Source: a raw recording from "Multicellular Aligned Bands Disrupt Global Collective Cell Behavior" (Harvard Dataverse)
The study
The authors confine primary pig aortic valve interstitial cells to circular collagen islands, microcontact-printed on polyacrylamide gels of about 20 kPa, and study their collective behavior. The cell type is inferred from the paper; the files are unlabelled.

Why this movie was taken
It is one of many untreated islands revisited about once a day, to record how such groups change over culture days 1-4. Separate experiments used faster time-lapse or calcium depletion. The island is nominally 400 µm across, in standard medium (DMEM, 10% FBS). Grey is 10x phase contrast, with no fluorescent marker shown; about 1 µm per pixel (inferred). One panel, four frames: day 1 (0.0 h, about 24 h after seeding), day 2 (27.5 h), day 3 (50.8 h) and day 4 (80.1 h). Per the paper, medium was changed every 48 h and a caspase dye (not shown) was added before imaging. Single cells cannot be followed between frames. The island was relocated and cropped each day, so focus, contrast and position vary; black margins lie outside the camera field. Each frame was divided by its smoothed background, then shown at one fixed contrast.

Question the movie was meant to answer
How do the number, shape, alignment and arrangement of cells on a confined circular island change, if at all, over days 1-4?

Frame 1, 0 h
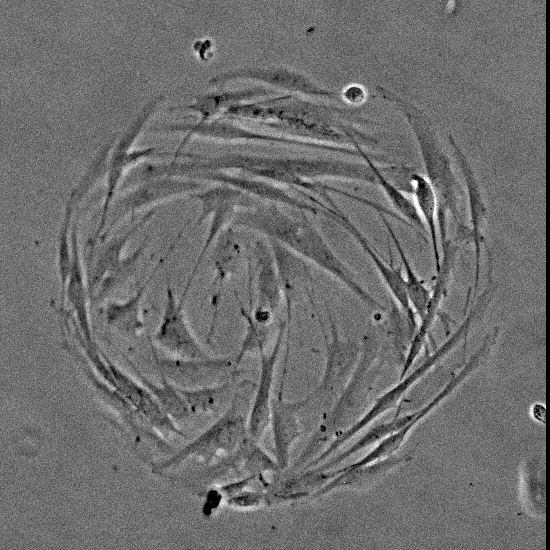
Valve interstitial cells, the fibroblast-like cells that maintain the collagen matrix of the aortic valve leaflet, are living here as a small confined community. They grip the printed collagen through integrins and pull on the gel with actomyosin. In other work, stiff substrates and serum push them toward a contractile myofibroblast state; without a marker, that state cannot be read here. The surrounding gel offers little to hold, so the circular boundary limits spreading and steers cell shape. The daily visits ask whether division, loss, migration and contraction reorganize the group.

About a day after seeding, the cells have attached, spread and filled out the circle, but not as a packed sheet. Rim cells are long and thin and mostly follow the edge, in overlapping bundles at the left and lower right, consistent with the boundary already guiding them. Across the upper part they run side by side in a broad arc. The centre is less ordered: broad, flat or branched cells point in several directions, with apparent gaps between them. One thicker, bright-edged cell near the right rim is probably less spread or lying over neighbours. The round cell at the upper edge could be dividing, loosely attached or dying; one frame cannot tell.

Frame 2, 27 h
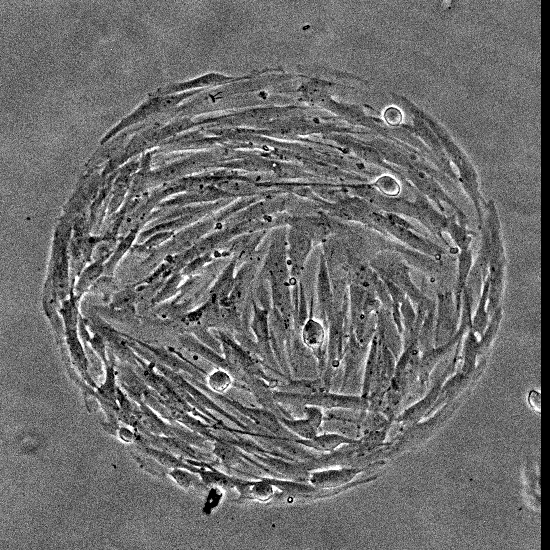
The community has become far more crowded, most likely because serum-fed valve interstitial cells divided, although daily snapshots cannot show individual divisions. Slender cells now pack side by side where broad, branched cells and apparent gaps filled the centre on day 1; sharper focus exaggerates the contrast but cannot explain so many more cell outlines. Several large, bright-rimmed round cells sit among them, some still tethered by a thin process. That fits mitotic rounding, but detachment or death would look similar without the caspase signal.

Crowding has also brought local order. Elongated cells tend to align with neighbours because their sides collide and exclude each other, and the rim cells still follow the boundary. The upper arc has thickened inward, a diagonal band fills the lower left, and central cells run roughly perpendicular to the arc. These domains do not merge into one direction. Near the left rim they converge on a smoother, wedge-shaped patch, perhaps a flattened cell or exposed substrate.

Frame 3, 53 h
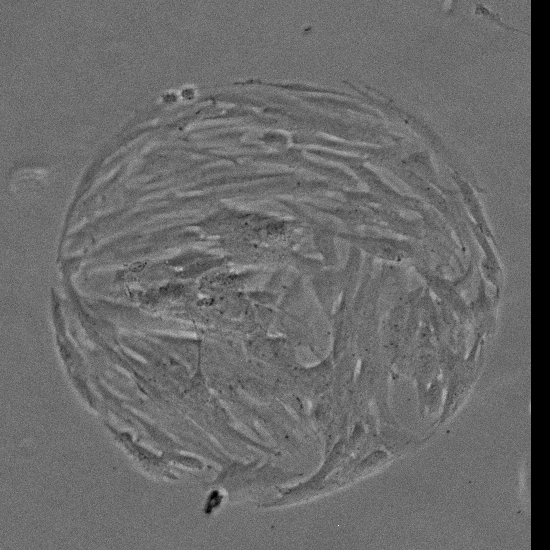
The community seems to have moved from filling its space to revising its order at the centre, while most of its surroundings hold. The upper arc, the diagonal lower-left band and the crosswise cells right of centre keep nearly the same directions as on day 2. The convergence at the left rim also persists, about 35 µm further round, so it probably marks a lasting mismatch between alignments. In other disc-confined layers of spindle-shaped cells, the fixed edge direction forces such defects to exist (PMC8767198).

The centre did change direction. Crosswise cells have retreated to the right, and inward of the convergence the cells now lie along a single left-to-right axis, about 30° from their day-2 slant. Crowding therefore has not locked the layer, although turning cannot be told from replacement a day apart. Broad, flat areas, one with a smooth curved edge, have also appeared; they may be thin, spread cells or exposed substrate. A darker, granular group along the new axis may be piled-up or stressed cells; phase contrast cannot decide.

The large, bright round cells are gone. They may have divided and respread, or died and washed away. A pair of smaller, dark-centred round bodies sits on the upper-left rim, either daughters or dying cells. Weaker contrast blurs cell borders, so further growth in number cannot be judged. The near-circular outline shows no wholesale detachment or contraction.

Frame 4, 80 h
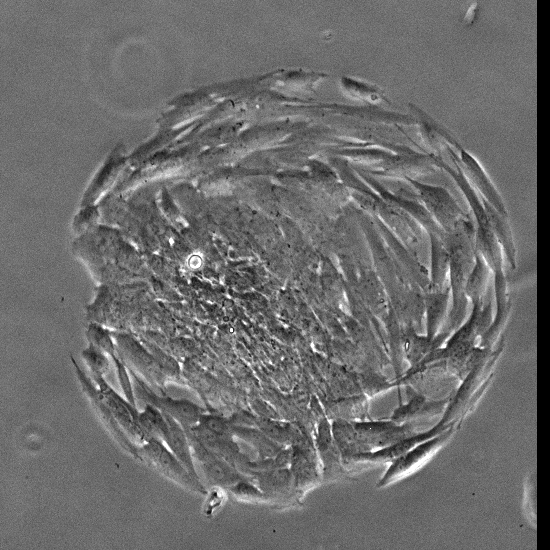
The community is bringing its centre into one shared direction inside a partial ring, while losing grip on parts of its boundary. The upper arc has narrowed toward the rim, from roughly 185 to 115 µm deep, and elongated cells on the right curve to join it. The centre no longer lies left to right: it runs obliquely, close to the direction of the lower-left band, which has held its own. Alignment across the central 230 µm rose from about 0.4 to about 0.7, where 1 is fully parallel. The convergence no longer points into the left rim; instead arc and centre meet at a sharp angle at the upper left. One central axis with mismatches toward its ends resembles the two-defect state of other disc-confined spindle cells (PMC8767198).

The granular patch has become a broad, dense, finely textured mass whose striations carry this oblique direction. Sharper contrast helps reveal it, but its spread suggests tightly packed or layered cells, perhaps with deposited matrix.

The left margin has pulled inward by about 25 µm into concave scallops between attached points; the lower edge is notched and the upper left indented more shallowly. Actomyosin tension probably now exceeds adhesion locally. Smooth, bright-bordered spaces at the lower right, crossed by thin processes, look partly like exposed substrate, from retraction or cell loss. One small, bright round cell above the mass could be dividing or dying. Net cell number remains uncertain.

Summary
Valve interstitial cells grip the printed collagen, pull on it with actomyosin and can barely spread beyond it, so the edge guides rim cells while crowding aligns neighbours. At 0 h, about a day after seeding, long cells followed the rim and formed an upper arc, while broad, branched cells and gaps occupied the centre. By 27.5 h slender cells packed the island, probably through division, and formed differently oriented domains that converged at the left rim. At 51 h the arc, lower-left band and convergence persisted, but left-to-right cells, flat areas and a granular group had replaced part of the crosswise centre. By 80 h the centre had become a broad, textured mass sharing one oblique direction with the lower-left band, inside an incomplete ring formed by a narrower arc and curved right-side cells. The left margin had pulled in by about 25 µm, the lower margin was notched, and smooth spaces had opened at the lower right. Tension exceeding adhesion is a plausible cause, though cell loss could contribute. Crowding thus did not fix the arrangement: the centre changed direction on both later visits, while arc and lower-left band largely kept theirs.

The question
Partly answered. Cell number almost certainly rose between 0 and 27.5 h, as gaps filled with slender cells; afterwards layering, blurred borders and changing contrast prevent a reliable count. Shape shifted from mixed broad and elongated cells to mostly slender ones at 27.5 h, then to flat areas at 51 h and an unresolved central mass at 80 h. Rim cells followed the edge throughout. Across the central 230 µm, mean alignment (1 is fully parallel) went from about 0.4 to 0.1, 0.4 and 0.7: a mosaic first, a common axis last. Three other untreated islands from the same series had strongly aligned centres by their second visit (about 0.7 to 0.9) and also showed dense, striated centres on day 4, so that end state recurs while the timing varies. None of this shows the mechanism.

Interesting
1. The left rim, where domains converged at 27.5 and 51 h, coincides with the scalloped margin at 80 h. An alignment defect may concentrate stress and weaken adhesion there. Low confidence: one island, and the margin is also notched elsewhere. Test by mapping orientation and traction across many islands, with and without myosin inhibition.

2. The granular group at 51 h lies inward of the left-rim convergence and within the region occupied by the textured mass at 80 h, so it may have seeded layering, matrix deposition or an early nodule. In myoblast sheets, cells accumulate at stationary comet-like defects and start a second layer there, helped by matrix they secrete (PMC10019763). Low to moderate confidence, because focus and contrast changed. Test with confocal stacks of nuclei, actin and collagen, plus caspase and calcium stains.

3. Several large round cells at 27.5 h were absent at 51 h, when only a pair of smaller, dark-centred bodies sat on the rim, and one small bright round cell appeared at 80 h. Division may slow with crowding, or dead cells may have been washed away at medium change. Low confidence. Test with continuous imaging, EdU and phospho-histone H3 labelling, and the caspase signal.

